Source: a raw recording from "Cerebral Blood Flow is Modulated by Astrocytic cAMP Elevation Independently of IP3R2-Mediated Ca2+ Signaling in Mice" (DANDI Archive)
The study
Astrocytes wrap the brain's blood vessels. The authors ask whether raising astrocytic cAMP changes vessel diameter, and whether this needs calcium release through IP3R2. In the test mice, astrocytes carry bPAC, a bacterial enzyme that makes cAMP under blue light.

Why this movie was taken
It is one of many recordings, from the control group for the bPAC mice. Male, 12 weeks, awake; somatosensory cortex from above, one-photon macroscope. The raw metadata names an Itpr2 (IP3R2 gene) mouse line; this animal's genotype is not otherwise stated. Albumin-mScarlet labels blood plasma, so vessels are bright. Left: fluorescence. Right: smoothed change from the first 14 s, -5% (black) to +5% (white), mid-grey none. Bright lines along both walls mean widening, dark lines narrowing; one bright and one dark wall means movement. Blue light 14.2 to 15.2 s; its leak into the camera can dim all vessels then. Clip 0 to 89.4 s, 150 frames, about 0.6 s apart, each averaging 3 raw frames; an excerpt of a longer recording. Small sideways shifts were corrected and broad brightness changes divided out. Scale not recorded.

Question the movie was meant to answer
In a control mouse, do surface vessels change in width or position before, during or after the blue-light pulse, and if so which ones and when?

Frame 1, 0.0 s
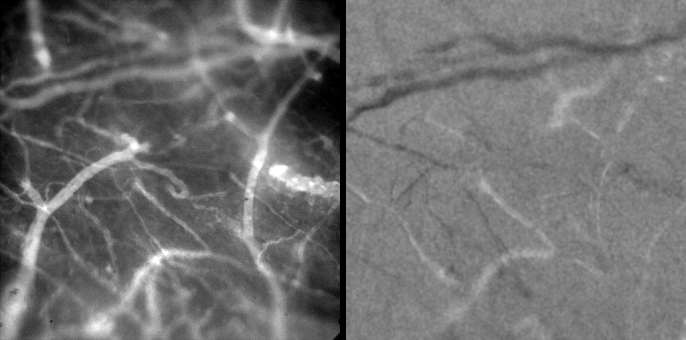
Blood is flowing through the surface arterioles and venules of an awake mouse's somatosensory cortex, with albumin-mScarlet filling the plasma and so outlining each lumen. Smooth muscle around arterioles sets their calibre; venules have little contractile wall and mostly follow pressure and flow passively. Astrocyte endfeet cover vessels within the cortex and line the brain surface beneath the pial vessels, but are unlabelled here. In other work, astrocytic signals have been linked to both dilation and constriction. In test mice, blue light would drive bPAC to make cAMP in astrocytes; this control, presumably without working bPAC, shows what the vessels do on their own, or in response to light alone.

The network is already slightly off its pre-light average, well before the pulse. The blurred large vessels crossing the top, probably above the focal plane, carry dark lines mainly along their outer sides, suggesting a slightly narrower pair, though displacement is possible. A branching vessel lower in the field, and a short segment below that pair, are brighter along their length, consistent with greater width or plasma content. Slow vasomotion or arousal could cause such differences, as could small focus shifts. One frame cannot separate these, nor firmly assign arteriole or venule.

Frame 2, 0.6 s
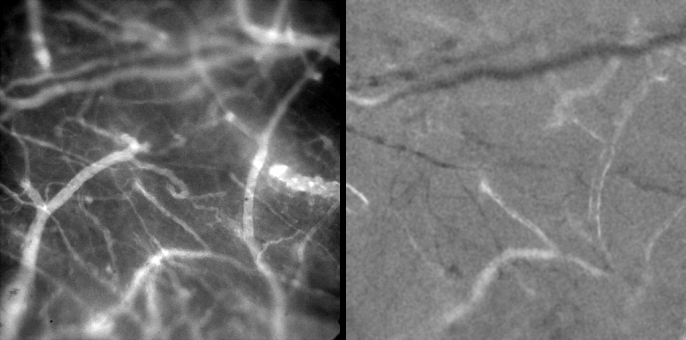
Before any blue light, the vessels are already drifting in different directions, as expected in an awake cortex. The long vessel on the right side of the field now has faint bright lines along both walls where it had mostly one, and it measures about 8% wider than its pre-light average, up from about 2%. Its side branch and the right-hand extension of the lower branching vessel brighten with it, as connected parts of one widening tree would. The lower branching vessel's trunk also stays brighter, while a thin vessel at left stays dim. Slowly varying smooth-muscle tone could underlie the widening, with pressure as an alternative; two frames cannot show a trend.

The blurred upper pair changed faster and unevenly: part of the upper vessel's dark line has faded, and the left end of the lower one has turned bright while the rest stays dark. The brightness fills the lumen at that end rather than pairing a bright wall with a dark one. That weakens my earlier suggestion of narrowing; blood with a different red cell content entering from the left fits better, and the blur suggests vessels above the focal plane, perhaps dural.

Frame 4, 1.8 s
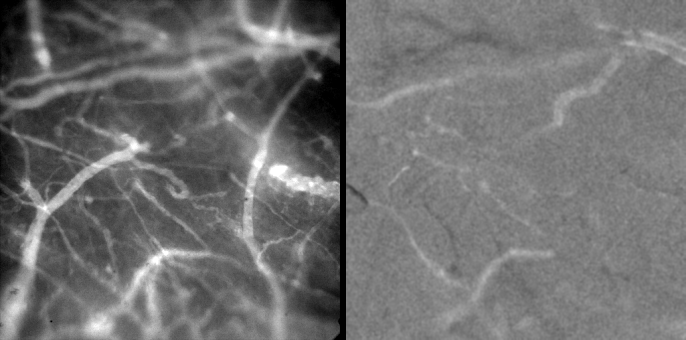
Blood is probably being shared unevenly and changeably among the branches, so much of this pre-light activity may reflect lumen contents rather than wall tone. The lower blurred large vessel went from dimmer to slightly brighter than average within about a second, mainly along its lumen and without paired bright and dark walls. A passing shift in the red cell to plasma ratio fits this best, with focus as an alternative; it spread from the left end that was already bright at 0.6 s.

Smaller vessels also change segment by segment. The lower branching vessel keeps its bright trunk up to a junction while its side branches fade, the tortuous segment below the large pair brightens more evenly, and the thin dim vessel at left has recovered. In other work, red cells distribute unevenly at branch points (PMC6750893), which could produce this.

The long right-hand vessel has lost its paired bright walls and is back near its average width, so that widening was brief. Similar paired lines now mark the vessel at the upper right edge, which measures about 4% wider than average.

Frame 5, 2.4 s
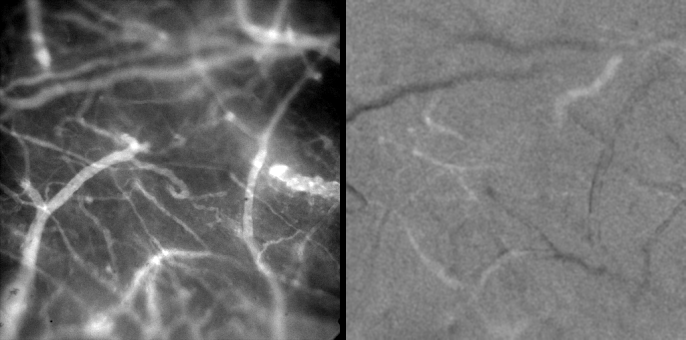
Plasma content still seems to be fluctuating from one segment to the next before any light, while the right-hand vessel narrows. The lower blurred large vessel has gone from slightly brighter to clearly darker than average along much of its length in 0.6 s, and the upper one has darkened too. The lower vessel's lumen signal fell by roughly a tenth to a fifth while its width changed by under 3%, so changing red cell content fits better than constriction, with focus shifts or breathing-related pressure as alternatives.

Smaller vessels do not follow together. A bent thin vessel and a forked one below the large pair have brightened along more of their length, while a neighbouring thin vessel has flipped from bright to dim. The lower branching vessel's trunk has faded, yet the tortuous segment stays bright. This patchiness argues against one shared focus shift.

The long right-hand vessel is now about 4% narrower than average, having been about 8% wider at 0.6 s. Its dark line is stronger along one wall, but the lower vessel's right-hand extension and the diagonal branch that joins it darken in parallel, so narrowing along a connected tree, probably arteriolar, is likely. The upper-right vessel's paired bright lines have largely faded, so any widening there was brief.

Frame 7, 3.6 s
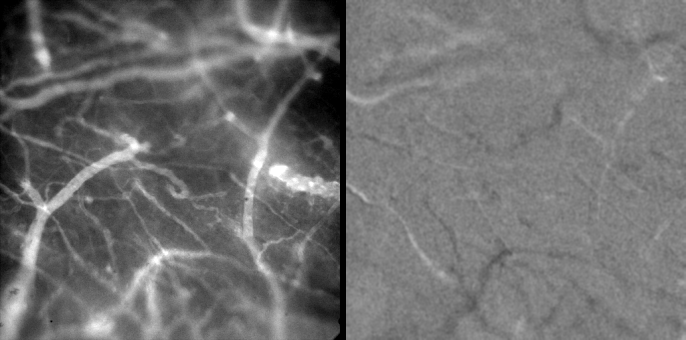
Individual branches keep filling and emptying of plasma signal on their own schedules, still with no blue light. The tortuous segment lost its brightness within about a second and is now dim over part of its length. The lower branching vessel's trunk has darkened over two successive frames, together with its branches. These are mostly single dark lines along the lumen, which fits more red cells displacing labelled plasma better than narrowing. By contrast, the thin vessel at left has stayed bright throughout, and the stretch in line with it at the left edge has turned from dark to bright. A plasma-rich stretch of blood may be passing, but flow direction cannot be read at this frame spacing.

The lower blurred large vessel is bright again at its left end, with the darker upper vessel running above it. This repeats the state at 0.6 s, when brightness at this end came before brightness along the lumen, so another plasma-rich stretch may be arriving. The long right-hand vessel's dark wall has faded and its width is back at or slightly above average, so within about three seconds it has widened, narrowed and recovered, as spontaneous vasomotion would allow.

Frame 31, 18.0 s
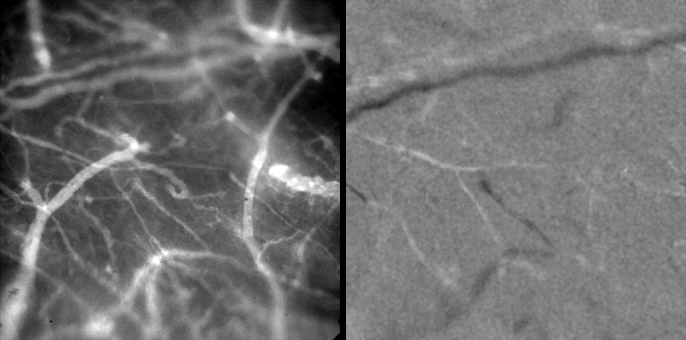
The right-hand tree keeps narrowing and widening through the blue pulse, in a pattern already under way before it. The long right-hand vessel, probably an arteriole, and its side branch narrowed together near 9 s, by about 8% in the main vessel, then widened by about 6% near 11 s. They were already narrowing at 13.8 s and reached about 7% below average at 14.4 s, during the light. Camera leak dims lumens slightly then, but the walls also drew closer; width was near average by 15.6 s. In other work light alone can dilate arterioles (PMC5290324); no lasting dilation appears here by 18 s. The upper-right vessel also narrowed, by about 7% near 9.6 s, with tissue movement at 10.2 s.

Plasma content pulses separately. The lower blurred vessel flashed near 4.8, 8.4 and 12.6 s and again near 16 s. The chain of small vessels in the lower half and the left-edge loop flashed clearly at 12.6 s and again just after the light, so light is not required. After each flash the blurred vessel darkened along its lumen with little width change, most strongly from 14 s. The thin vessel below it went from dark to bright after the latest flash. The lower branching trunk brightened strongly from 12.6 to 14.4 s, then turned dark again.

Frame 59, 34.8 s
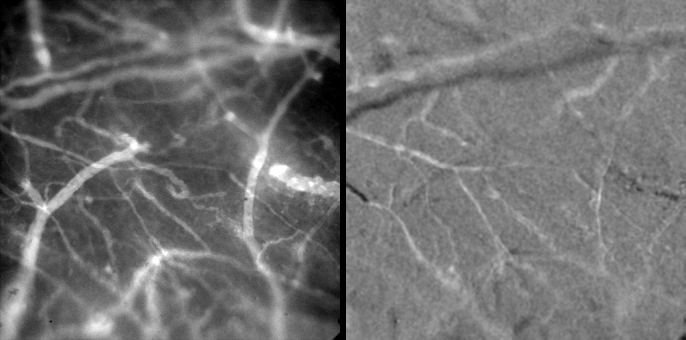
About 20 s after the pulse, the network shows no shared, lasting widening or narrowing; calibre swings in the right-hand tree and plasma pulses elsewhere both continue. The lower blurred vessel flashed near 21, 24.6 and 28.2 s, about every 3.6 s, and the chain of small vessels flashed with it, weakly by 28 s. The thin vessel below dimmed around these flashes and is bright again, so its brightness is a recurring state, not a maintained dilation. The lower branching trunk brightened near 25 s, darkened, and has largely recovered.

The short segment at the left edge stands out: it has stayed strongly dark for about ten seconds, while the thin vessel continuing from it stays bright. Local narrowing is possible, but red cells routed into one branch could do the same.

The blurred pair now divides into a brighter upper and a darker lower vessel. Each changes along its own lumen and neither moves much, so plasma and red cells shared differently between two channels fit better than displacement. The long right-hand vessel was about 7% narrow at 33.0 s and is about 4% wide now, with both its branches brightening along their length. This is mainly a swing in calibre, with a small sideways shift; smooth-muscle tone or a pressure change could drive it.

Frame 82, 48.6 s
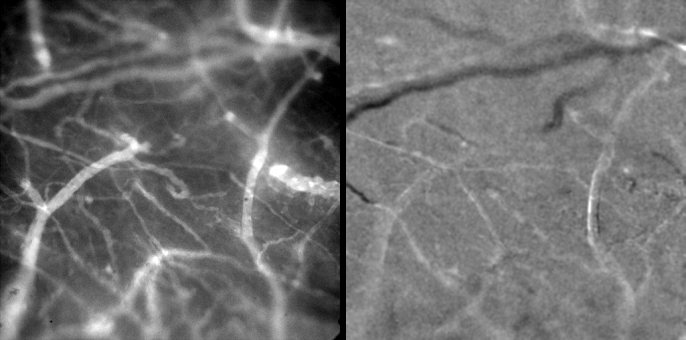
About 20 to 30 s after the light, the right-hand tree went through its two largest widenings so far. The long right-hand vessel reached about 10% above average at 35.4 s, narrowed to about 6% below at 42.6 s, then widened to about 11% at 44.4 s, with paired bright walls and brighter branches each time. It has stayed wider than average since, by 3 to 8%, and has also shifted sideways by less than a tenth of its width, leaving a bright left wall beside a dark line. A late effect of light cannot be excluded, but similar swings preceded the pulse, peaking near 8%.

Plasma and red cells were also redistributed in repeated pulses near 37, 42 and 46 s. At 46 s a chain of small vessels in the lower half and the loop at the left edge brightened while neighbouring thin vessels darkened, then most recovered by the next frame; the lower blurred vessel flashed bright before turning dark. No blue pulse coincided with these; movement or a venous pressure change is a plausible trigger.

The left-edge segment had lost its dark signal shortly before the last burst and regained it within 0.6 s, which weakens local narrowing there. The large left vessel is faintly brighter across its lumen and at most 1 to 2% wider.

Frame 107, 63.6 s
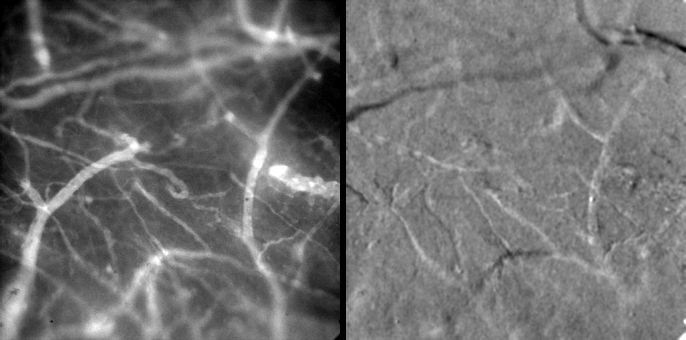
Plasma-rich blood keeps sweeping through the network, nearly 50 s after the light, with flashes near 50, 53, 59 and 62 s. In the latest, at 61.2 s, the lower blurred vessel brightened at its left end, within 0.6 s the brightness lay along its lumen, and by the next frame it had mostly gone. That sequence fits a plasma-rich stretch travelling rightward. The left-edge loop and the chain of small vessels in the lower half flashed with it, while the thin vessel below the blurred pair was dark, then turned bright again.

Movement followed this burst: fine relief appeared across the tissue at 63.0 s. The upper-right vessel narrowed by nearly a tenth at the same time and also shifted, so it looks darker along one side; in other work dural vessels constrict during running (PMC4181491), but this vessel's layer and the mouse's behaviour are not known here. The long right-hand vessel's width kept swinging, about 6% above average at 60.0 s, slightly below at 63.0 s and slightly above now, and its bright wall has become patchy. The large left vessel brightened at 62.4 s and is nearly back, so neither shows lasting dilation. The lower branching trunk has stayed dark for over three seconds, through the burst; red cell enrichment could explain it.

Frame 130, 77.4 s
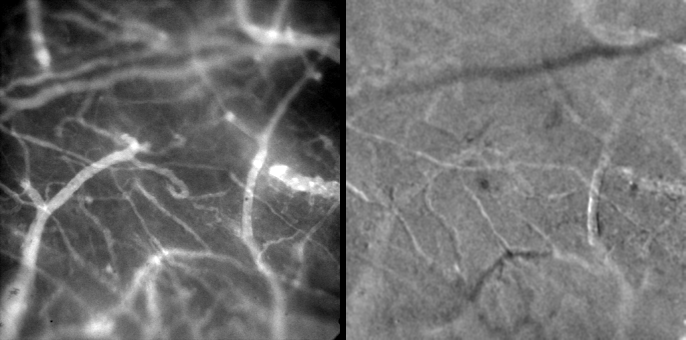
About a minute after the light, blood contents have been rearranged repeatedly in nearly the same order, with flashes of the lower blurred vessel near 66, 69, 72 and 75 s, which points to a recurring haemodynamic rhythm rather than a delayed light response. Near 75 s the vessel brightened from its left end, and the left-edge loop and lower small vessels flashed, while fine relief across the tissue showed that the brain moved. The thin vessel below turned from dark to bright within 0.6 s and stayed so. The blurred vessel then darkened across its lumen for over a second and is now recovering, fitting plasma-rich blood followed by red-cell-rich blood, though defocus remains possible. Movement or breathing, acting through venous pressure, is a plausible trigger.

The long right-hand vessel was about 5% narrow at 65.4 s, widened to about 8% above average at 71.4 s, narrowed again at 75.0 s, and is now about 4% wide and shifted sideways, giving a bright left wall beside a dark line. The lower branching trunk had recovered by 73.8 s and darkened again after the burst, arguing against lasting constriction. The upper-right vessel has gone from dark to bright. The large left vessel's faint brightening lacks clear paired walls.

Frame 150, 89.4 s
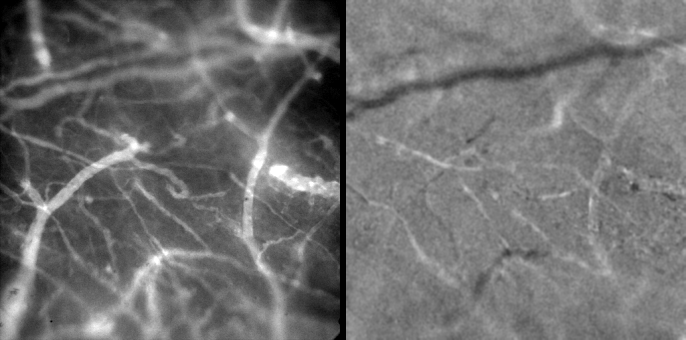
The same haemodynamic sequence has run again, more than 70 s after the light, so it looks like a recurring feature of this awake network rather than a light response. The lower blurred vessel flashed near 78.6, 81.6, 84.6 and 88.2 s. In the last of these, at 87.6 s, it brightened at its left end while the left-edge loop and lower chain of small vessels flashed and the thin vessel below darkened. Within 0.6 s the brightness had spread weakly rightward. The thin vessel then turned bright, and the blurred vessel is now strongly dark along its lumen, fitting red-cell-rich blood following plasma, although defocus remains possible.

The flashes come 3 to 3.6 s apart, far slower than single breaths, which run near 2.5 per second in resting head-fixed mice (PMC6893036). Slow pressure or flow oscillation is likelier, unless sparse sampling disguises the breathing rhythm.

The long right-hand vessel narrowed to about 7% below average near 81.6 s, and the upper-right vessel narrowed with it. The right-hand vessel then widened to about 7% above at 85.8 s, with its branches brightening, and is now near average. This is the same swing seen before the light, so the tree, probably arteriolar, still shows vasomotion and no vessel shows lasting dilation or constriction.

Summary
Smooth muscle sets arteriole calibre, while venules follow pressure and flow. Albumin-mScarlet marks plasma, so red cells, width, focus and position can all change a vessel's signal. Two activities run throughout this recording. First, the long right-hand vessel and its branches widen and narrow together, by 5 to 11% in the main vessel and within seconds, before and after the light; this fits vasomotion in a probable arteriole. The large left vessel varies by only 1 to 3%. Second, the lower blurred vessel flashes every 3.0 to 5.4 s (mean about 3.8 s), usually brightening from its left end along the lumen, and many flashes include the left-edge loop and a chain of small vessels. Flashes near 1.8, 4.8, 8.4 and 12.6 s precede the pulse, so the burst just after it belongs to this activity. The thin vessel below usually dims around them. Between about 14 and 55 s the blurred vessel's dark phases were generally deeper or longer. Fine relief across the tissue near 63 and 75 s shows movement. No vessel showed lasting dilation or constriction.

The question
Largely answered. Before light, the right-hand vessel was about 8% wide at 0.6 s and 8% narrow at 9 s; the upper-right vessel widened at 1.8 s and narrowed near 9.6 s. During light, the right-hand vessel was about 7% narrow, but narrowing had begun by 13.8 s and ended by 15.6 s, matching earlier swings; camera leak dims lumens slightly then. Afterwards it widened by 10% at 35.4 s and 11% at 44.4 s, averaging 6% above baseline from 43 to 50 s, and about 1% after 60 s. With a short baseline and one recording, a small late light effect cannot be excluded. Sideways shifts, under a tenth of a vessel's width, occurred in the right-hand vessel (48.6 and 77.4 s) and the upper-right vessel (63.0 s). The blurred pair changed mainly in lumen brightness, not position.

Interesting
1. The lower blurred vessel and the thin vessel below change in opposite directions, the thin one slightly earlier. Shared pressure could redistribute blood between them. I am confident of the recurrence but not its cause; undersampled breathing could create the apparent rhythm. Faster imaging with respiration and locomotion recordings would test this.

2. The diagonal branch joining the lower branching vessel follows the right-hand vessel's width closely, whereas the trunk beyond their junction hardly does: at 63.6 s the branch is bright while the trunk is dark. The branch may belong to the right-hand tree, with the trunk reflecting red cell content. Confidence is moderate; labelled red cells and line scans would separate haematocrit from width.

3. The upper blurred vessel is brighter from roughly 22 to 45 s, while the lower is darker on average. The lumens trade brightness with little shift, so altered sharing of blood between the two is likelier than displacement. Confidence is low to moderate; depth-resolved imaging with a dural marker, alongside no-light trials, would test it.

